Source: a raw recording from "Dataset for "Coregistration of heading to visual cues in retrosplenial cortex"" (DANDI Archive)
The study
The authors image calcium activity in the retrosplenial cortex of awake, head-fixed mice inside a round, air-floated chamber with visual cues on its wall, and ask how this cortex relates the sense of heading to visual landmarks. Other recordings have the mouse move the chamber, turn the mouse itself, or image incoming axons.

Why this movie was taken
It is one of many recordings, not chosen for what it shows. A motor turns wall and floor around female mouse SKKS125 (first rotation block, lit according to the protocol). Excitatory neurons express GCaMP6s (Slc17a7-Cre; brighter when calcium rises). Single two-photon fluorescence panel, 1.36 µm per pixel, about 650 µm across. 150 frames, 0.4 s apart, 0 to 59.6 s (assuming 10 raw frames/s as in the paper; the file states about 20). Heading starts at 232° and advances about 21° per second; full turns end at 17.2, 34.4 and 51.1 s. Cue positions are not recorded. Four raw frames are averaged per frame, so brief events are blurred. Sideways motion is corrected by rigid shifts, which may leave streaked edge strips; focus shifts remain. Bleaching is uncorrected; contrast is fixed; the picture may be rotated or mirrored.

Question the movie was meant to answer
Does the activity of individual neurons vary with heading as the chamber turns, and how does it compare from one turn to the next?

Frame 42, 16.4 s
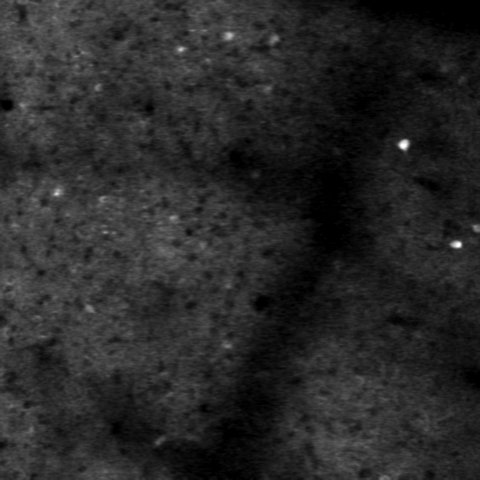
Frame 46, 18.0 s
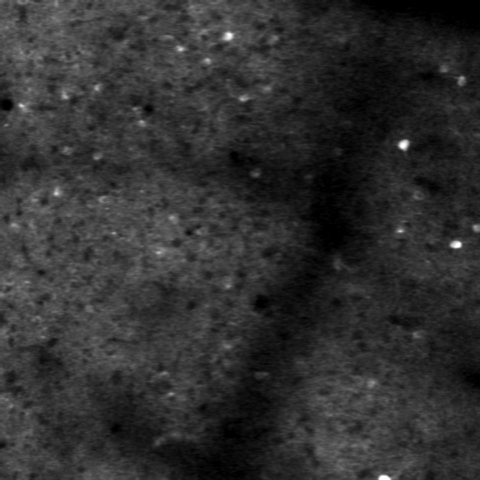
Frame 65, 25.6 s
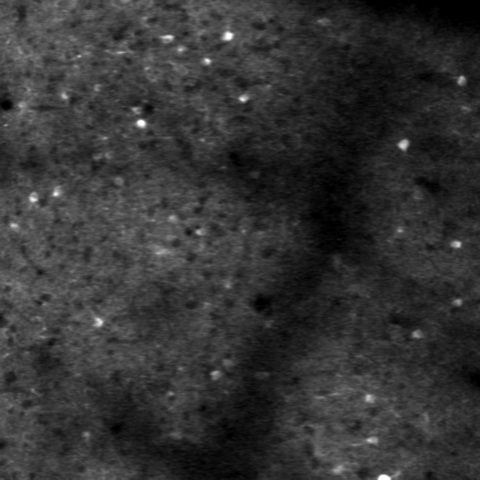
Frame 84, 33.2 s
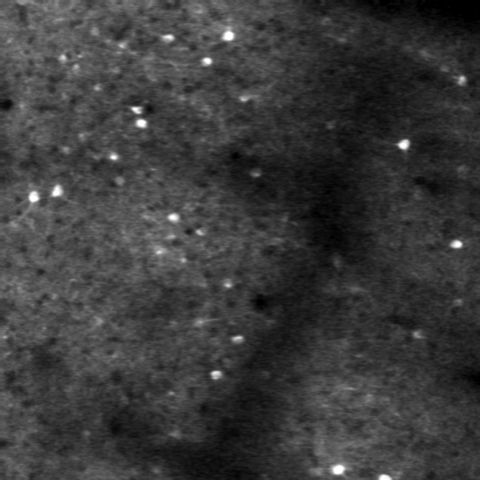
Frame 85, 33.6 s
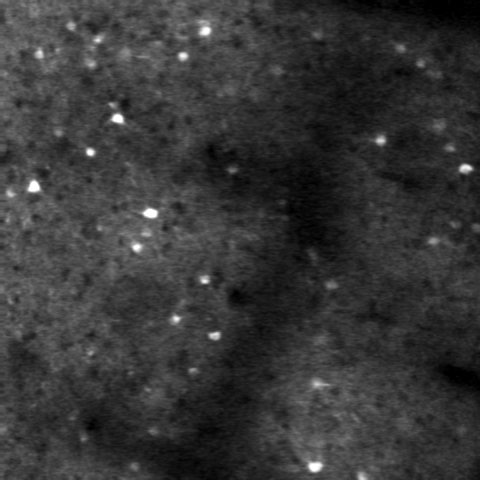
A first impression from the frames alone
Group recruitment tends to follow tissue disturbances by a few seconds. Frames: four later group appearances each come about 2-6 s after a disturbance. The texture shift at 14.0-14.8 s precedes recruitment at 17-18 s, the jump at 33.6 s (blur again at 35.2 s) precedes 37-40 s, the depth slip at 42.8 s precedes 47-48 s, and the step and blur at 50.8 s precede 53-54 s. The field is sparse between some of these pairs, especially at 35.6-37.2 s. Established: movement and arousal modulate cortical activity, and GCaMP6s rises quickly compared with this lag. Inference: neurons may be recruited after a movement, for instance in a rebound or arousal phase, and not by heading. The strongest alternative is that tissue settling back into focus reveals cells on the same delay. Against this, texture was nearly stable during the 37.2-40 s and 46.8-47.6 s rises. The series is short, recruitment near 25.6 s had no clear disturbance before it, and the pattern was noticed after the fact.

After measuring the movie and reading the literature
Activity dips after brain shifts, then recovers
In three of four moments when a mouse's brain shifted under the microscope, the glow of nerve cells fell for a few seconds and then returned to roughly its earlier level, so the groups of cells that seem to appear afterwards look more like recovery than extra recruitment, although the cause of the dip is not known.

Movement and arousal are known to raise and suppress activity in retrosplenial cortex, so neurons lighting up a few seconds after a tissue disturbance could be a delayed recruitment. The tests that would settle it, body video, pupil, a structural channel or a blood-volume measure, are not available. The trigger and mechanism are therefore untested.

The four disturbances are real: texture correlation collapses at the times the reader gave. Activity then rises, by more than random onsets give (p=0.006; windows chosen afterwards, four events). In three of four the field rise exceeds every one of 40 undisturbed windows. I had first called these rises ordinary; that was too strong.

The reading as recruitment is still not supported, because the reader measured from the bottom of a dip. In three of four events somatic brightness first fell by 3.6, 7.9 and 12.1 grey levels, and ended +1.3, -0.4 and -2.4 from where it began. The fourth hardly moved. The average excess is -0.55 (p=0.72), but with four events an excess below about 4 would escape notice, and event 1 did end higher.

Focus loss explains the first moments, when somata lose contrast while the field mean holds. It does not explain the rest: using only in-focus frames, the dip remains in three of four, and soma-poor neuropil dims too. Network quieting, blood volume or a small plane offset remain. Dark pixels dim proportionally more, as blood would cause, but the display floor would do the same; the shadow did not widen consistently.

Many risers were not bright before, and similar numbers were lost. Because the plane changed at 33.6 and 42.8 s, that turnover may be anatomical.

Processing misleads once: the sideways return at 50.8 s coincides with new edge strips, so it is probably late registration. Frame averaging cannot reach the later windows.

Elsewhere, dip plus recovery appears at 2 of 9 onsets in four movies, and a late rise at 5 of 9; those disturbances were mostly weaker, so this is weak evidence either way. Heading does not organise the population mean (autocorrelation -0.08 at one turn); single cells were not tested.

The source passages read do not discuss this. The nearest paper opened, PMC7438634, shows running-facilitated and running-suppressed retrosplenial neurons; only the time course after a tissue shift is left as new, in three events.

Conclusion: a dip and recovery after three of four tissue shifts in one movie, a case of a known kind, without shown recruitment and without a known cause.

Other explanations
1. Movement or arousal recruits extra neurons after a delay (first reader). About 15%. For: rise p=0.006, larger than undisturbed rises; many risers not active before; event 1 excess. Against: no average excess over pre-event level (weak test), 1 of 4 events without a rise by this measure, late rise at 5 of 9 onsets elsewhere.
2. Refocusing alone. About 15% as sole cause, a contributor early on. For: normalised texture similarity to the recovered state climbs from 0.89-0.92 to 1.0 with the somata after events 2 and 3. Against: in-focus dip in 3 of 4; dip-to-recovery similarity 0.93-0.95 against 0.94-0.98 in undisturbed blocks (events 2 and 3 are slightly below that range). Texture itself depends on activity.
3. Blood-volume dimming as the cause of the dip. Not excluded. For: timing about 2.4 s; the fractional dip is largest in the darkest pixels in 4 of 4 events against middle-brightness pixels (0.22/0.14/0.13/0.08 against 0.15/0.11/0.11/0.06), though the display floor would also do this. Against: no consistent shadow widening.
4. Heading sets the population mean. Unlikely: autocorrelation at one turn -0.08. Single-cell tuning not tested.
5. Chance plus hindsight, n=4.

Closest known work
Nearest: PMC7438634 (opened, passages), two-photon imaging of mouse retrosplenial CaMKII neurons: 25.9% positively and 17.1% negatively correlated with running in darkness. Same: area, excitatory cells, movement-linked increase and suppression. Left as new: only the time course, a dip at about 2-3 s and return by about 5-7 s after a tissue shift, in 3 events of one movie with no movement record.
PMC12119086 (opened, passages): two-photon GFP signals change with locomotion and with vessel dilation; brain motion should on average lower ROI signal. Differs: V1/ACC, about 1% and an increase at locomotion onset.
PMC7318612 (opened, passages): axial shifts of several microns in behaving mice cause false intensity changes. Differs: boutons in V1, structural channel available.
PMC10238096 (opened, passages): neuromodulatory axons and VIP-type interneurons; the latter return to baseline 1-2 s after stillness. Differs: cell types.
PMC6458908, PMC13326863 (abstracts only): infraslow population fluctuation tied to arousal; twitches followed by pupil dilation.

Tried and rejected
My earlier statement that similar rises occur without disturbance: troughs exist (4.4, 10.8, 20.8, 28.4 s), but the rises after them are smaller, so I narrowed it.
Classing the finding as an artefact: dropped, because the dip survives in in-focus frames in 3 of 4.
Circular-shift lag test: late positive lobe p=0.02 in this movie, mirrored before the event (0.28 at -3.2 s, 0.29 at +4.8 s). Elsewhere mixed: rec_16005637 p=0.00 for level, 0.42 for rate; rec_16005726 0.16 and 0.00; others not significant.
Speed in rec_16005724: field +0.63, somata -0.35, texture loss -0.10; plane drifts there, no conclusion.
Shadow width: inconclusive. Dark corner: clipped, uninformative.
Data handling: averaging 4 raw frames mixes displaced images in frames such as 33.6 and 50.8 s but cannot reach the +1.6..6.8 s windows. Registration delay produces the sideways return at 50.8 s. The fixed contrast clips black and the brightest cells, so amplitudes are not calcium amplitudes. The excerpt is 600 of 7550 raw frames, so more events probably exist untested.
Time base: the file states about 20 frames/s; if so lags halve. 21 and 42 degrees per second both lie within 3-7 rpm.

